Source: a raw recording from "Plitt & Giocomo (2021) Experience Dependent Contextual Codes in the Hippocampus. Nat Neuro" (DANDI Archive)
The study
Head-fixed mice ran virtual linear tracks whose appearance could be blended between two extremes (morph 0 and 1), while hippocampal CA1 neurons were imaged through an implanted cannula. It asks how prior experience shapes how CA1 represents position and context. 'Rare morph' mice trained largely on the extremes; 'frequent morph' mice saw all morphs equally often.

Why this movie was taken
It is one excerpt of many recordings, not chosen for its content. Awake male CaMKII-cre rare morph mouse; two-photon imaging of the pyramidal layer; GCaMP6f in excitatory neurons brightens as calcium rises. Left: fluorescence. Right: rise above each pixel's clip median, divided by local noise; active cells are bright spots, fine speckle is noise. Laps: 111 (morph 0.25) until 1.0 s; 112 (0) 2.8-13.6 s; 113 (0.5) 15.3-26.1 s; 114 (0.5) 27.7-39.1 s; 115 (0) from 41.3 s. Rewards: 7.4, 19.8, 31.6 s. Licking: 6.1-10.0, 18.4-22.2, 30.3-33.6 s. 140 frames, about 0.32 s apart, each averaging 5 raw frames; 2x2 binned, aligned, smoothed over neighbouring frames, so brief events are blurred. No scale.

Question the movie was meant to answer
Which cells become active, when and where in the field, and does this relate to track position, morph, running, licking or reward?

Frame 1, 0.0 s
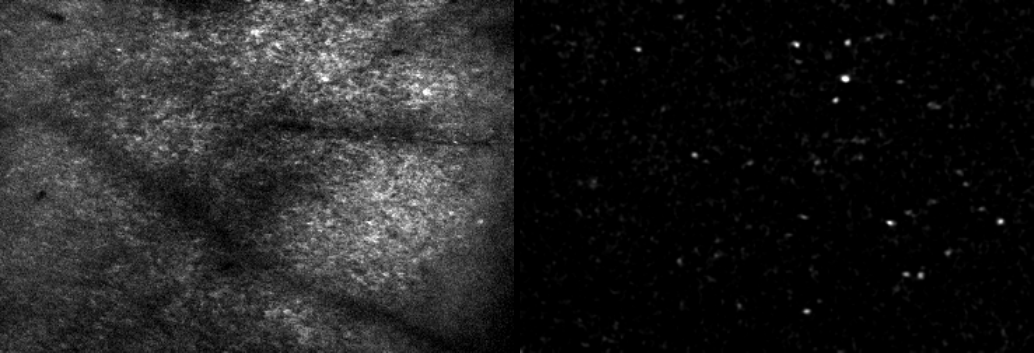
CA1 pyramidal neurons form a thin, densely packed sheet. As the mouse runs, many of them act as place cells: each fires within a stretch of the track when input from CA3 and entorhinal cortex, gated by local inhibition, drives it hard enough. Spikes open voltage-gated calcium channels, and GCaMP6f reports the calcium that enters, decaying over several hundred milliseconds, so glowing cells have fired recently rather than necessarily at this instant. Changing the environment can make the population remap; the morphs test whether a mouse trained mostly on the extremes assigns intermediate scenes to a familiar map.

At this moment the mouse is finishing lap 111, morph 0.25, and the network is in its usual sparse state. About a dozen compact, soma-sized spots stand clearly above their own baseline, while the many other neurons in the granular tissue are near theirs. The active cells are scattered, with inactive tissue between them, as expected in CA1, where neighbours generally do not share place fields. They probably include cells tuned to the track's end, but one frame cannot separate position from running or context. Blood vessels, which absorb light, probably cast the dark branching bands; few active cells there may therefore mean poor visibility rather than silence.

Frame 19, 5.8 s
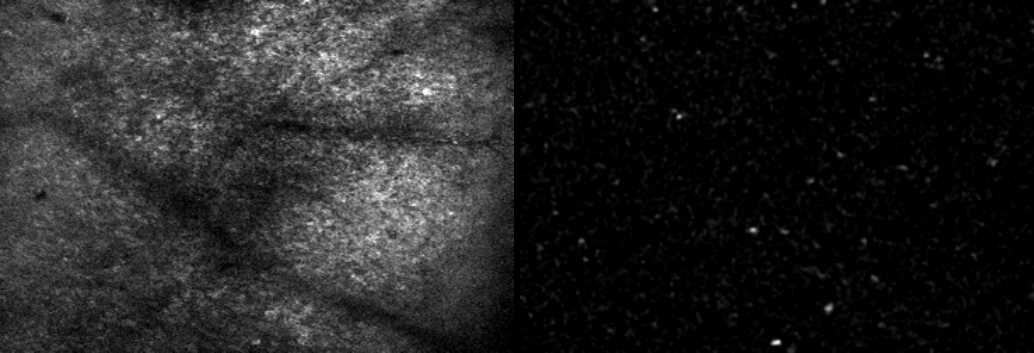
CA1 is passing activity rapidly from one small group of neurons to another. None of the brightest cells from the end of lap 111 still stands out, and different scattered somata flare and fade within about a second. One cell toward the right edge rises at 3.9 s, peaks at 4.2 s, is weakening at 4.9 s and is lost by 5.5 s, as expected of a short burst followed by calcium clearance and GCaMP6f decay.

This turnover fits place cells handing over as the mouse advances, with inhibition keeping each group small, but one pass cannot show it. Lap 115, also morph 0, offers a test: position-tuned cells should return in similar order.

Strong transients were more numerous around the end of lap 111 and the gap between laps than at the start of lap 112. The mouse was speeding up over this stretch, from about 46 to 74 cm/s, so slowing does not explain the drop; the change of scene could, though so few cells make this tentative. Now, just before licking begins, only a handful are active, with no sign of a broad anticipatory surge.

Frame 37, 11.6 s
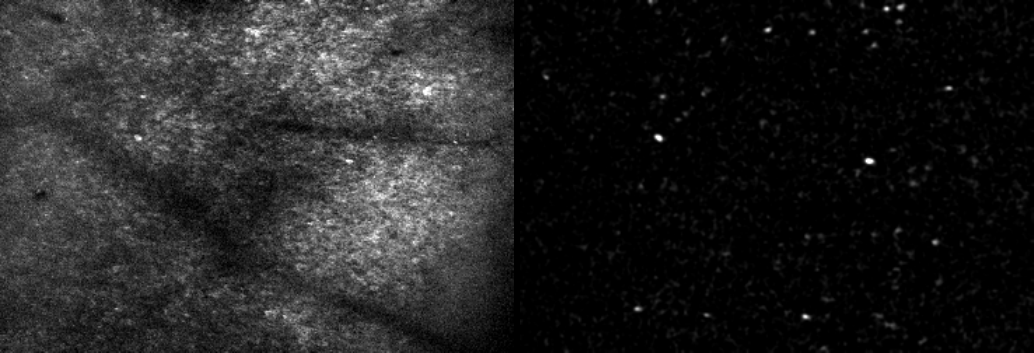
CA1 does not answer the reward with a broad surge; instead its active group shrinks as the mouse stops. Licking begins at 6.1 s, yet a dozen or so somata stay active until 7.4 s, while the mouse is still covering the last 50 cm to the reward. By 7.8 s, standing at about 287 cm, only about four stand out. Reward and stopping coincide here, so laps 113 and 114 must separate them.

One cell beside the lower diagonal vessel is already strongly active at 6.8 s, before the reward at 7.4 s. It stays bright to 8.4 s and fades by 8.7 s. Reward delivery therefore did not start its burst; its place on the track, the approach or licking could have.

A few other cells flare at 8.4-8.7 s, but almost none stand out at 9.7 s. The mouse averages only 3 cm/s from 8 to 10 s, so it enters no new place fields and loses the running drive.

By 11.6 s activity has recovered to about ten scattered somata, led by two strong new ones on opposite sides of the central vessels. The mouse is running again, near 350 cm, engaging cells with fields there, but release from licking coincides with this.

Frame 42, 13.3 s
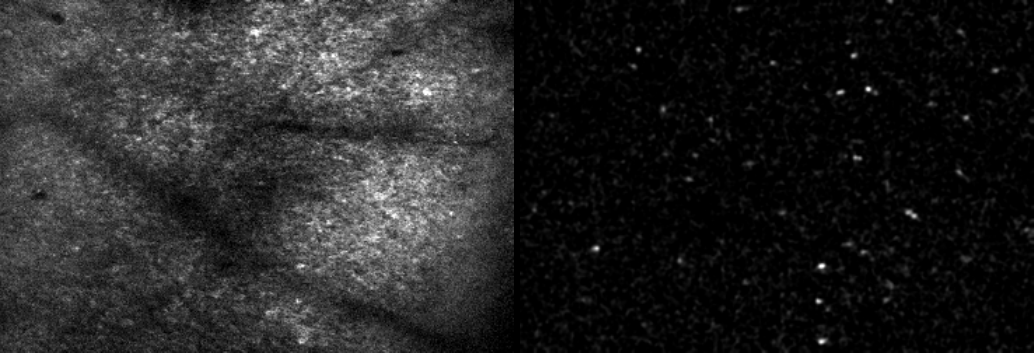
CA1 hands activity through several short-lived groups in under two seconds as lap 112 nears its end. Of the two strong cells at 11.6 s, the left one is fading by 12.0 s and lost by 12.3 s, and the right one is lost by 12.6 s. A cell in the right-hand patch that was faint at 11.6 s peaks at 12.0-12.3 s and is fading by 12.6 s, while a cell near the central vessel flares at 12.3 s and is nearly lost by 12.9 s. Their bursts overlap and are staggered, as expected if the mouse, running at nearly 60 cm/s, is crossing partly overlapping place fields; a passage of time since reward could produce the same order.

By 13.3 s more than a dozen modest transients are present, including three somata flanking the lower diagonal vessel. That closeness may be chance. The count resembles the end of lap 111, but mostly different cells are active: only a couple of weak ones, at the upper margin and in the upper left, lie at the same places and fired near 415 cm in both laps. The two laps differ in morph, so this weakly suggests that track end recruits a similar number of cells but not the same set. Licking stopped three seconds earlier. Lap 113, at morph 0.5, will show whether these cells return.

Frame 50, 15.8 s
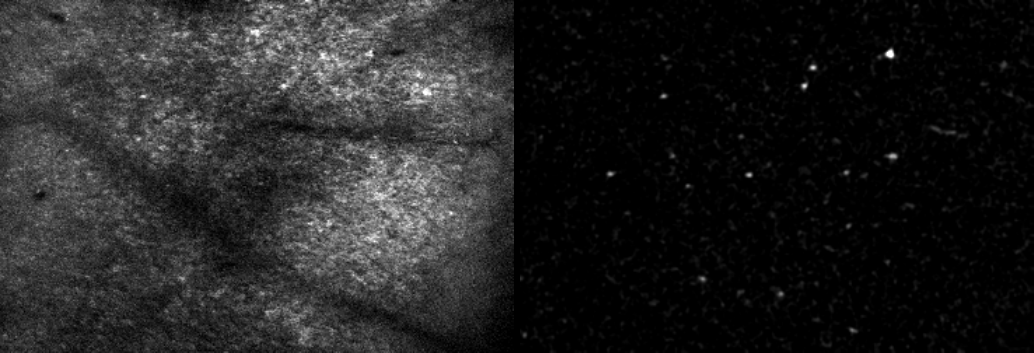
CA1 keeps turning over through the pause between laps, and a different small group is active as lap 113 begins. The three somata flanking the lower vessel have dimmed by 13.6 s, as lap 112 ends, and are lost by 14.2 s. Scattered cells then carry activity through the gap, including a strong one at the upper margin that is still bright at 14.9-15.2 s and nearly gone by 15.5 s. This cell and a weaker one close by also fired in the previous gap, at 2.6 s and 1.6 s, so firing between laps is a repeated feature of these two cells. The mouse keeps running at about 70 cm/s through the gap, so they could follow running, time since lap end or the change of scene; movement along the visible track is not needed.

By 15.5 s a strong cell appears in the upper right and brightens to 15.8 s. Two weaker somata, close to each other but some distance from it, rise with it, and a cell below the horizontal vessel that peaked at 15.5 s begins to fade. They are candidates for start-of-track fields or the morph 0.5 scene, and lap 114, with the same morph, can test this. The faint streak beside the vessel is more likely vessel movement than an active dendrite.

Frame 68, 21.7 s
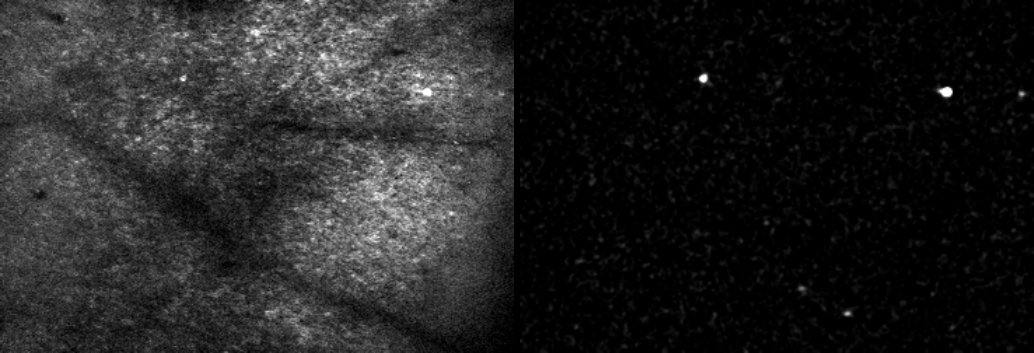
CA1 narrows from a fast-changing ensemble to a few strong, longer-lasting bursts as the mouse slows and stops for reward in lap 113. The strong cell seen at lap start is lost by 16.8 s. More than a dozen other somata are active at 17.8 s, while the mouse runs at about 75 cm/s, but the group thins from 18.8 s as it brakes and licks, and only a handful remain by 19.1 s, before the reward at 19.8 s. The lull therefore does not need reward delivery. By 20-22 s the mouse is almost still at 289 cm, which probably holds it within a few place fields, keeping their cells firing while recruiting few others.

One cell near the upper right corner is active at 18.8 s, stays strong to about 20 s and fades by 20.7 s. In the patch below it, a soma bright at 19.7 s gives way to a neighbour that stays strong through 21.7 s, a candidate for reward or consumption; an upper left soma joins it only from 21.3 s. A cell beside the lower vessel is bright at 19.7-21.0 s. It lies several cell widths from the one active around lap 112's reward, so it is a different neuron and does not show tuning shared across the two morphs. Again, reward evokes no broad surge.

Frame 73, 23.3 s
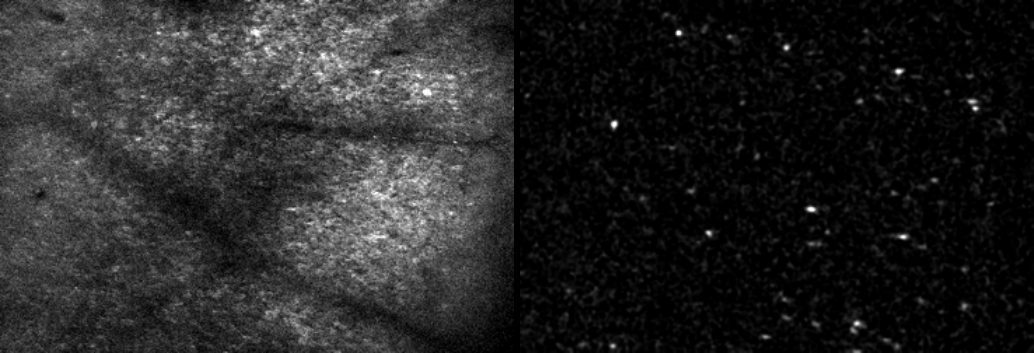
As licking ends and the mouse moves off, CA1 switches from a few sustained bursts to many short, staggered ones. Both dominant cells are still strong at 22.0 s. The one in the upper left has lost about half its signal at 22.3 s and is gone by 22.6 s, and the one in the upper right patch weakens through 22.6 s. They probably stopped firing around the last lick at 22.2 s, leaving calcium clearance and GCaMP6f decay. The right one stays bright in raw fluorescence at its own baseline, probably through strong expression or high resting calcium.

Near the upper margin, a soma active at 22.3-22.6 s gives way to a neighbour by 23.0 s. By 23.3 s about twenty scattered cells are active. Recruitment also recovered after licking in lap 112. The mouse has just left its stop at 289 cm and advances to 335 cm by 24 s, so the repeat supports the idea that running into new place fields rebuilds the ensemble. Release from licking remains an alternative, because the two come together in both laps.

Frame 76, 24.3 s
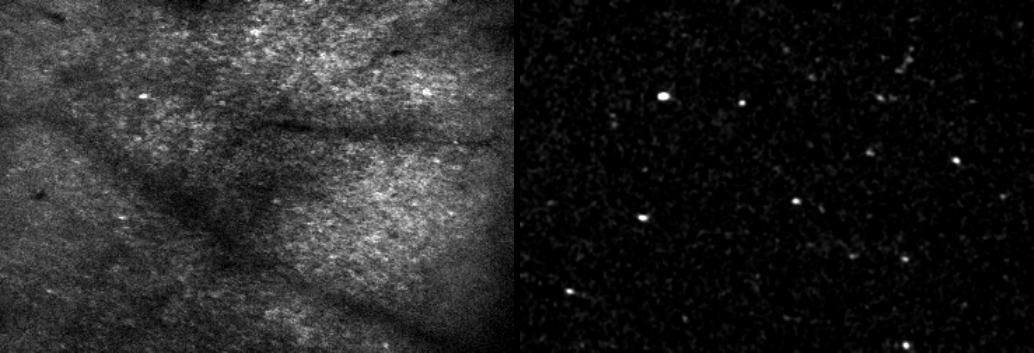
CA1 replaces nearly its whole active group within a second, about two seconds after licking stops and as the mouse picks up speed toward 350 cm. On the left, a soma strong through 23.6 s has lost about half its signal by 23.9 s, and one in the upper right peaks at 23.6 s and is lost by 24.3 s. Meanwhile a new set starts rising at 23.6 s: one in the upper left, one beyond the diagonal vessel, another farther down on that side, and one by the central vessels. The upper left cell becomes the strongest, bright in raw fluorescence too, and still holds at 24.3 s, so it probably fired a sustained burst.

Old and new groups overlap briefly, and the new members are spread across the sheet, as expected if the mouse enters a stretch where several unrelated cells have fields. A replay-like synchronous event is less likely, because the transients persist, their peaks are staggered and the mouse is running, though blurring limits this. Lap 114, also morph 0.5, offers the test: these cells should return shortly before its end.

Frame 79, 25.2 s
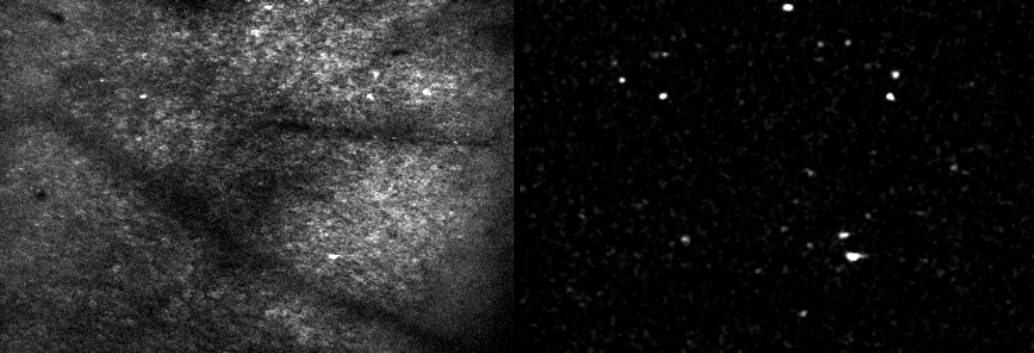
CA1 hands activity on again within about a second of lap 113's end. Most of the group active at 24.3 s, including the cells beyond the diagonal vessel and by the central vessels, fades through 24.6 s and is largely lost by 24.9 s. The upper left soma outlasts them, weakening only gradually; it probably has a wider field or fired a stronger burst, leaving more calcium to clear.

Their replacements rise in sequence. One soma above the horizontal vessel is already bright at 24.6 s, and one in the lower right patch strengthens from 24.6 s to become the strongest by 25.2 s. Each gains an active close neighbour about 0.3 s later, while another cell lights up at the upper margin. These staggered onsets fit successive late-track fields better than one synchronous burst. The two close pairs may be chance, since CA1 neighbours rarely share fields. Licking stopped three seconds ago, so it cannot directly drive this turnover, and the mouse is running steadily at nearly 70 cm/s, so a change of speed is an unlikely cause too.

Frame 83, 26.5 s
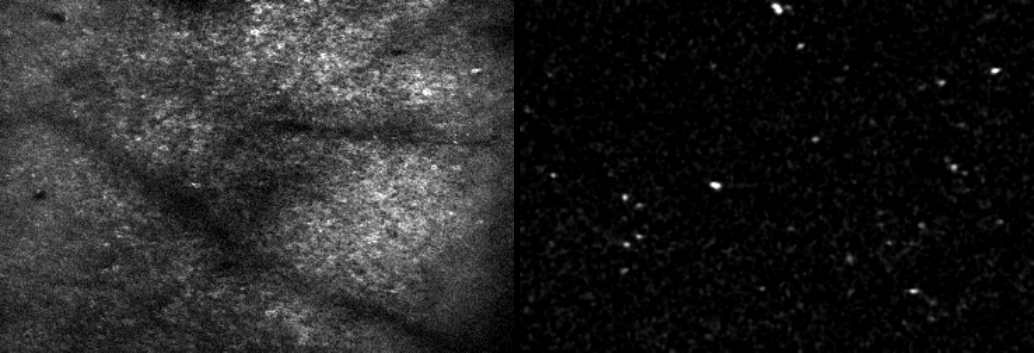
CA1 keeps handing activity on as lap 113 ends at 26.1 s, with no silence or network-wide burst at the boundary. The two somata above the horizontal vessel are lost by 25.9 s, and the strongest cell of the lower right patch fades more slowly, to near baseline by 26.5 s. Two other cells in that patch flare together at 25.5 s, peak at 25.9 s, and one is lost and the other weakening by 26.5 s, so they probably fired only in the lap's last stretch.

A soma by the central vessels behaves differently: it rises from 25.9 s, before the lap ends, and stays strong beyond it. Its firing therefore did not start with the transition, and an end-of-track field with lingering calcium would explain it. At the upper margin, one active cell gives way to a close neighbour around 26.2 s. A strong cell near that margin also marked the previous gap, but it lies a few cell widths from this one and is a different neuron, so no single upper margin cell has yet marked both ends of a lap.

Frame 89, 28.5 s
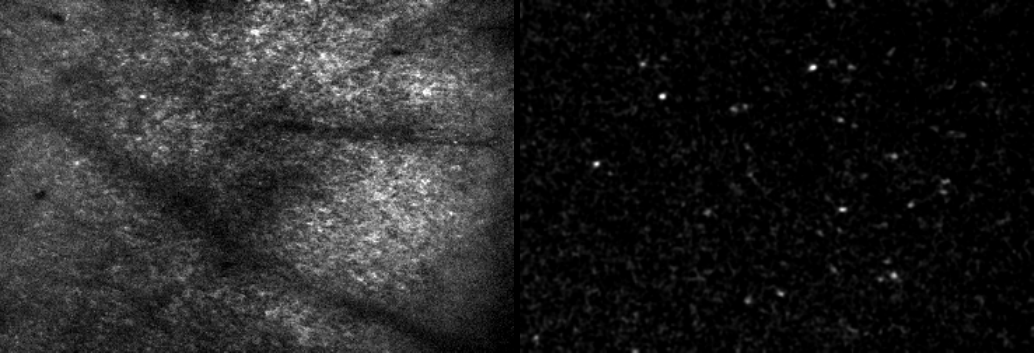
CA1 empties its between-lap ensemble and then repeats part of lap 113's opening sequence as lap 114 begins at 27.7 s, at the same morph 0.5. The soma by the central vessels has mostly faded by 26.8 s, supporting an end-of-track burst followed by calcium clearance. The strong upper margin cell dims from 27.2 s and is nearly lost by 27.8 s, as is a strong cell near the right edge that peaks at 26.8-27.2 s; both are candidates for transition tuning. A weaker upper margin soma flares at 27.5 s at the place where one fired in each of the two earlier gaps, so it is a better candidate.

At 28.1 s only one strong cell stands out, below the horizontal vessel. It is the soma seen at 15.5 s, firing about 20 cm into the track on both laps. By 28.5 s one of the two paired somata of that lap start follows, again near 40 cm, in the same order. These two therefore behave like start-of-track place cells, and they were silent early in lap 112 at morph 0. The strong upper right cell of lap 113's start does not return; place cells can skip laps. The brief thinning of strong cells at 28.1 s is not explained by licking or slowing, since the mouse runs at 64-70 cm/s.

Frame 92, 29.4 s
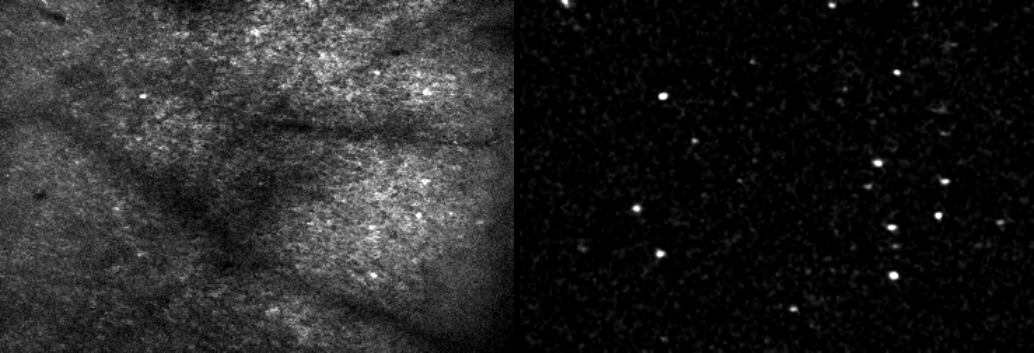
CA1 recovers quickly from its thin start and builds a larger, strongly active group about a second before licking begins. Two somata in the right-hand patch and one in the upper left strengthen first, by 28.8 s, while most of the cells that led at 28.5 s fade. Three more stand out by 29.1 s, one above the horizontal vessel and two below it. By 29.4 s another in the patch and two beyond the diagonal vessel are strong, just as one of the early patch cells weakens.

Staggered onsets with long overlap fit the mouse running into several overlapping early-track fields. Lap 113, at the same morph, was also busy just before licking, whereas lap 112, at morph 0, had only a handful active. The mouse ran fast in all three (64-75 cm/s), so speed is an unlikely cause; scene or chance could explain it. Many recruits lie in the bright patch, probably because cells are better seen there. The upper left cell is the one that led at 24.3 s, and the soma above the horizontal vessel also fired late in lap 113, at 25.2 s. Both now fire near 90 cm, so late-track tuning alone cannot explain them; two fields each is one possibility. The pair beyond the diagonal vessel are different cells from those of 24.3 s.

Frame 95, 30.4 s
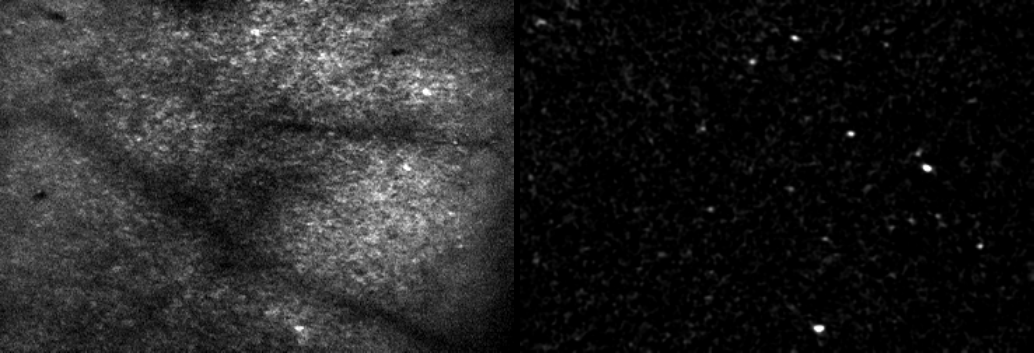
CA1 exchanges and shrinks its active group as the mouse nears the reward, and the contraction begins just before licking starts at 30.3 s. One early patch cell and the soma above the horizontal vessel are already weak at 29.8 s, but most of the strong cells of 29.4 s, including the two beyond the diagonal vessel, still hold. They weaken at 30.1 s and are at or near baseline by 30.4 s. This graded loss fits firing that had already stopped, with calcium clearance and GCaMP6f decay following. Licking probably did not start it; leaving the early-track fields or beginning to brake could.

A smaller set takes over in staggered order. One soma near the upper margin peaks at 30.1 s, while one high in the right-hand patch rises from 29.8 s and stays strong; its weaker neighbour fades sooner. Another, below the lower diagonal vessel, appears at 30.1 s and is strong by 30.4 s. It lies several cell widths from either cell that was active near that vessel around the earlier rewards, so three different neurons were involved, and its onset is not evidence that one cell is tuned to the approach across laps. A field near 160-200 cm would explain it as well.

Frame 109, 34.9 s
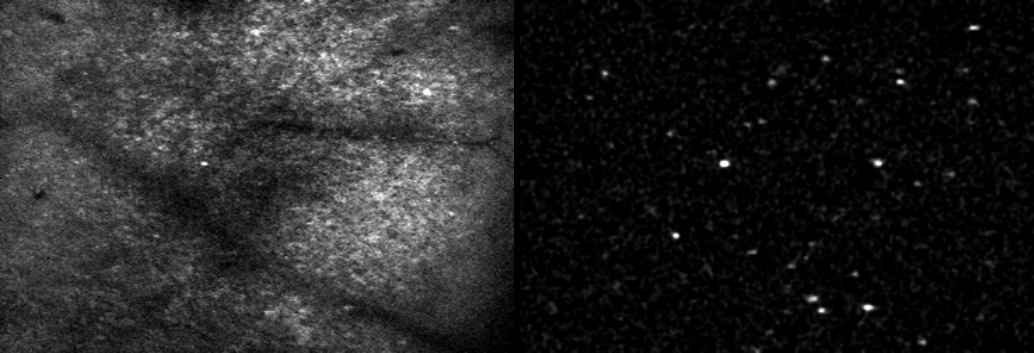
CA1 falls almost silent while the mouse stands at its third reward, then rebuilds its ensemble after licking stops. About ten somata remain active through the first second of licking, to 31.4 s, while the mouse is still creeping toward 231 cm. One above the horizontal vessel stays bright at 32.0 s, so its burst began before the reward at 31.6 s. By 32.7 s no cell stands out, and only faint ones appear at 33.3 s. This is the third lull, and as in lap 112 it deepens when the mouse stops (6 cm/s on average from 32 to 34 s) rather than when licking begins. Stopping removes the running drive and keeps the mouse from entering new fields; place cells elsewhere also fire less during immobility, even inside their fields [PMC13400744].

The soma below the lower diagonal vessel is strong through 31.0 s but lost by 32.0 s, so it fits the approach or a field there better than a reward response. The patch cell proposed as reward-linked in lap 113 shows no return, weakening that idea.

Two somata lead recovery at 34.3 s, and about twenty are active by 34.9 s as the mouse moves off. Three lie near the lower vessel, recalling 13.3 s, but that trio appeared at lap end, so matching place fields are doubtful.

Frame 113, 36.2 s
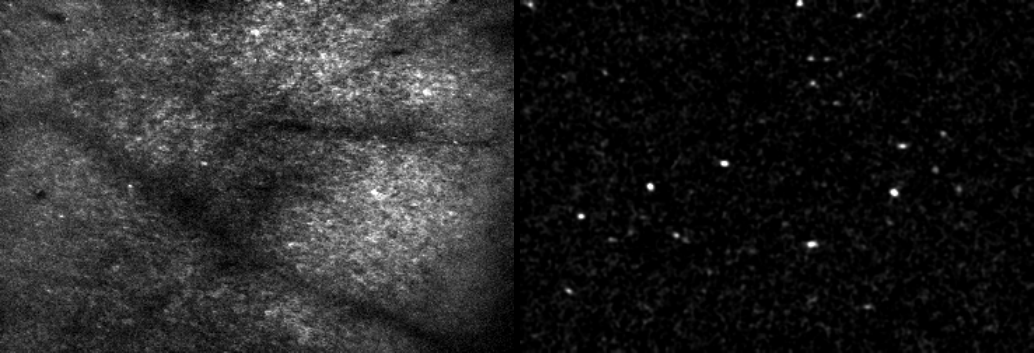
CA1 keeps its recovered ensemble at about the same size but exchanges most of its members in just over a second, as the mouse, running again, moves from about 250 to 290 cm and crosses successive place fields after the reward. Two of the first cells to recover fade at different rates: the soma in the right-hand patch weakens after 35.6 s and is lost by 36.2 s, while the strongest soma, left of the central vessels, holds through 35.9 s and only then weakens. The three cells near the lower vessel also fade to near baseline well before the lap ends, strengthening the doubt that they match the 13.3 s trio.

Replacements rise in steps. Two somata on the left begin around 35.6 s, one at the lower edge of the patch is strong by 35.9 s, and another within it by 36.2 s. Licking ended at 33.6 s, so it cannot directly time these onsets; position probably does, though rising speed or time since reward could. None of the strong cells that fired while the mouse stood at 289 cm in lap 113 returns as it passes that point now, so those bursts were not simple place fields. The 24.3 s group's test, shortly before lap end, is still to come.

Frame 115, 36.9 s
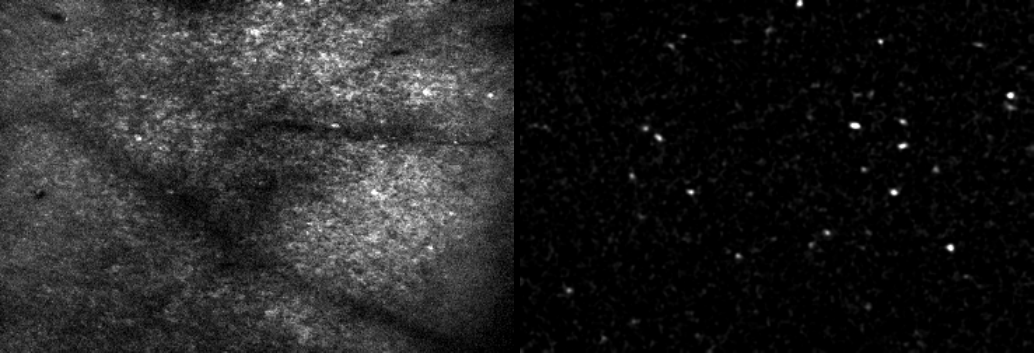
CA1 hands activity on again, with some bursts ending abruptly while others outlast them, as expected if place fields differ in width along the stretch the mouse is crossing. The strong somata left of the central vessels and near the left edge drop together from bright to faint by 36.5 s. A soma in the right-hand patch and one beside the horizontal vessel keep firing or clearing calcium and only weaken by 36.9 s.

Three replacements on the right rise from faint at 36.5 s to strong at 36.9 s: one by the horizontal vessel, one near the right edge and one low in the patch. Two close upper left somata also appear by 36.9 s. The stronger is not the upper left cell of the 24.3 s group, which lies several cell widths away. It sits exactly where a soma fired at 11.6 s, near 350 cm in lap 112, and it now fires near 330 cm. This cell therefore behaves as a late-track place cell at both morph 0 and morph 0.5, although it stayed silent in lap 113.

An upper margin soma stays active throughout, at or beside the place of the cell that fired in the first two gaps; if it is that cell, strict transition tuning is unlikely.

